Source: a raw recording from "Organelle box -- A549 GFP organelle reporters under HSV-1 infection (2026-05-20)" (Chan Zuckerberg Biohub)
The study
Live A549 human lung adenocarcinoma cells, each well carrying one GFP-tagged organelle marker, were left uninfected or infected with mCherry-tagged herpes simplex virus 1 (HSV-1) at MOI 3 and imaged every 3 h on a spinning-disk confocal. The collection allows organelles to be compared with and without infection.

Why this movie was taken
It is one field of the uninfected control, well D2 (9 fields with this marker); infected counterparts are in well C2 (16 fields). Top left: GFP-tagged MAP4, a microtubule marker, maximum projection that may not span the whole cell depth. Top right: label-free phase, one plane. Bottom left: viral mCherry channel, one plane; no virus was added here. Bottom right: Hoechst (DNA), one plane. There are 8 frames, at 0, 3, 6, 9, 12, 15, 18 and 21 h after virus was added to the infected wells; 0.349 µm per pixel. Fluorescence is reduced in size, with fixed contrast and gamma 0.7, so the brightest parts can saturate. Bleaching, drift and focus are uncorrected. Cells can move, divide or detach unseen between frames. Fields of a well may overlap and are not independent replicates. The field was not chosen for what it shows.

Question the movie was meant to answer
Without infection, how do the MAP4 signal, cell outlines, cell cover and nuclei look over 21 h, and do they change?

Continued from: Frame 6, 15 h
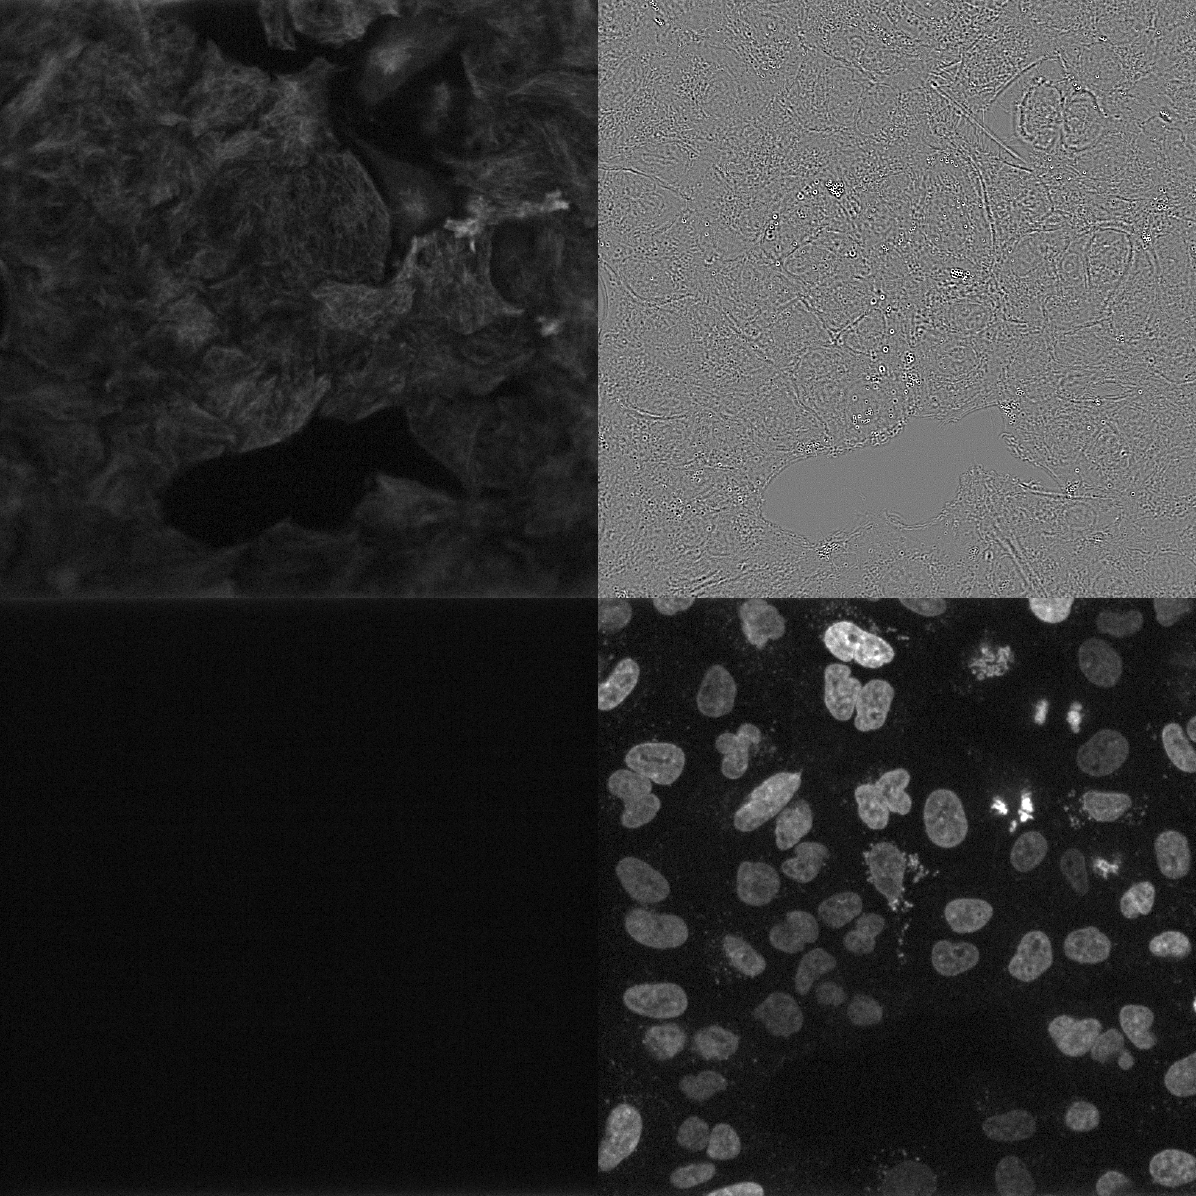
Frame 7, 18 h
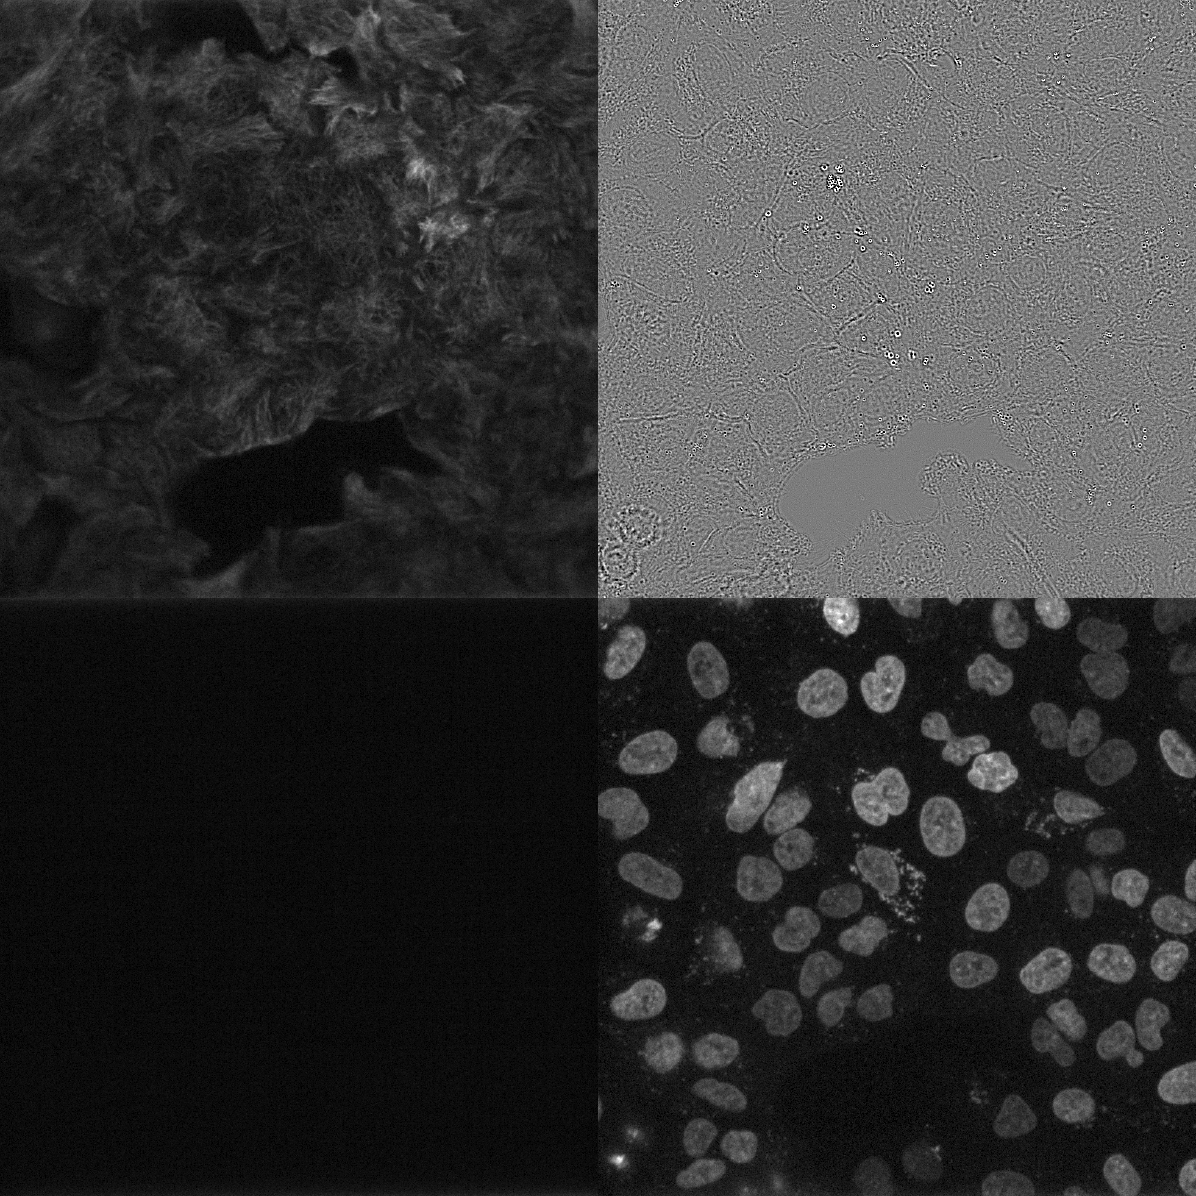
The mitotic cells in the upper sheet have returned to interphase and respread, so MAP4-marked interphase arrays now fill much of the space that was dark while they were round. The two compact plates have become a close pair of smooth, decondensed nuclei. The prometaphase cell has probably yielded the two nuclei now nearby, which carry similar DNA signal, though its anaphase fell between frames. Where the fourth cell had rounded, two faint interphase-like nuclei now lie, so it probably divided too.

The cell with uneven chromatin masses apparently survived: its place holds a bright, lobed nucleus and a dumbbell-shaped one with a narrow neck and about half as much DNA signal in this plane. This favours faulty segregation over death, perhaps with a chromatin bridge, and suggests how abnormal nuclei arise here without virus.

New rounding appears at the left. At the lower-left edge, a large interphase nucleus has given way to two adjoining round cell bodies with small, bright DNA spots, probably late division, though death is possible. Above them, condensed clumps have replaced another nucleus, within retracted surroundings.

Cells keep spreading into the main gap, chiefly from its lower-right margin. Hoechst specks persist beside intact interphase nuclei, so they do not mark imminent death.

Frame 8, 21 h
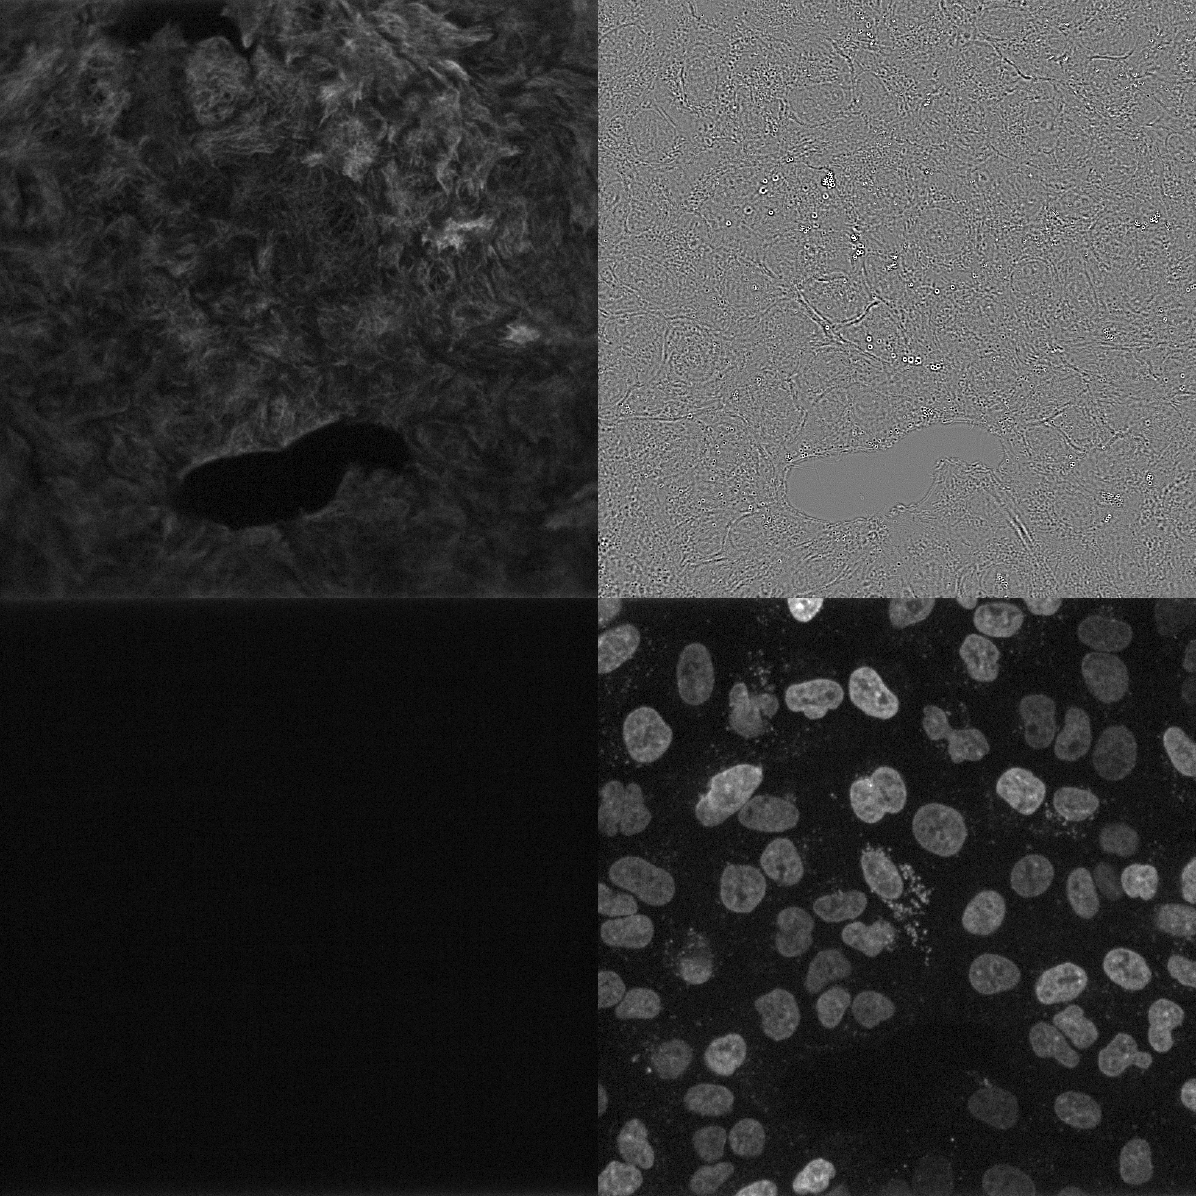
The two left-hand cells in question at 18 h survived and divided. Smooth, decondensed nuclei in a close pair replace the condensed clumps, and flattened cells with interphase-like nuclei replace the round bodies at the lower-left edge. MAP4-marked cytoplasm again covers the space that rounding had opened, so mitosis now fits better than death in both places. No clear mitotic figure is visible here.

Crawling and spreading have narrowed the main gap and smoothed its ragged margin, with MAP4 signal right up to the edge; an actin cable may help, but actin is unlabelled.

The dumbbell nucleus keeps its narrow neck while its former neighbour has moved away, consistent with a lasting defect from faulty segregation. Bilobed nuclei and Hoechst specks also persist.

Over 21 h, then, this uninfected sheet became more confluent, rounding was largely reversible, and abnormal nuclei existed without virus. MAP4 arrays remained dense, but focus-linked brightness swings make intensity a poor baseline.

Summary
A549 cells keep their sheet together by spreading, crawling and dividing, and their microtubules serve both shape and mitosis. MAP4 marks dense interphase arrays, which cells rebuild after division. At 0 h the sheet was subconfluent beside a wide gap, with a few separate cells and about a fifth of the field bare. By 6 h spreading cells had joined across parts of it; by 12 h they enclosed the main gap, and by 21 h only a smooth-edged opening of about 1,500 µm² (3 to 4% of the field) remained. Nuclei rose from roughly 55 to 80 in the field.

Divisions recurred: late anaphase or telophase at 3 h, a probable unseen division by 6 h, probable new daughters at 9 h, rounded mitotic cells and several new pairs at 12 h, and a cluster high in the sheet at 15 h, including prometaphase, a pinched pair, a probable faulty anaphase and a fourth rounded cell. More probable divisions appeared at the left edge at 18 h. Rounded cells generally respread by the next frame, favouring mitosis over death. Lobed nuclei were present throughout, and at least one abnormal nucleus probably arose through faulty segregation.

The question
Partly answered. Without infection, cell outlines remain flat and spread except during transient rounding (clearest at 3, 12, 15 and 18 h), and cell cover increases (compare 0, 6, 15 and 21 h). Most nuclei remain smooth interphase ovals, with a lobed minority, passing mitotic figures and no widespread condensation. MAP4 arrays remain dense wherever focus resolves them, without lasting collapse. MAP4-dark areas are not all bare: a patch high in the sheet has cell texture in phase throughout and moves with a nucleus, so it is a low-expressing cell. The mCherry channel stays at background.

MAP4 intensity is not answered: the blur at 0 h and the dips at 6 and 12 h are probably focus. Two sister fields were instead dimmest at 3 h and near their brightest at 12 h, so the swings are not a shared biological change; bleaching cannot be separated. One field at 3 h intervals cannot give division or death rates, or represent the well; comparison with infection needs well C2.

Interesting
1. A segregation error survived. Uneven chromatin masses with a fragment at 15 h preceded a dumbbell nucleus at 18 and 21 h, with roughly half the single-plane DNA signal of its presumed sister. A chromatin bridge or multipolar spindle could explain this. Confidence is moderate, because tracking spans 3 h gaps. Imaging every few minutes with labelled histone and centrosomes would test it, and untagged cells would show whether GFP-MAP4 contributes.

2. Hoechst specks persist around healthy-looking nuclei and do not need GFP-MAP4. They last for hours, and also surround the bright nucleus of the low-expressing cell. Near one nucleus on the right a bright MAP4 patch lies alongside them, but MAP4 at the specks is at most about 20% above its surroundings (15 and 18 h), and the larger central cluster shows no enrichment. Dye-filled or autofluorescent lysosomes, mitochondrial DNA or engulfed debris are possible. Confidence is low on cause. Lysosome staining and dye-free controls would help.

3. The gap's edge changed character. The ragged, lobed margins of 6 and 12 h became smoother by 21 h, largely as narrow side arms filled. In other epithelia, cells crawl at convex edges and use purse-string contraction at concave ones [PMC12527913], so contraction may have joined crawling here, but spreading alone could suffice. The smoothing is clear and the mechanism is a guess; actin and myosin imaging, with myosin inhibition, would test it.

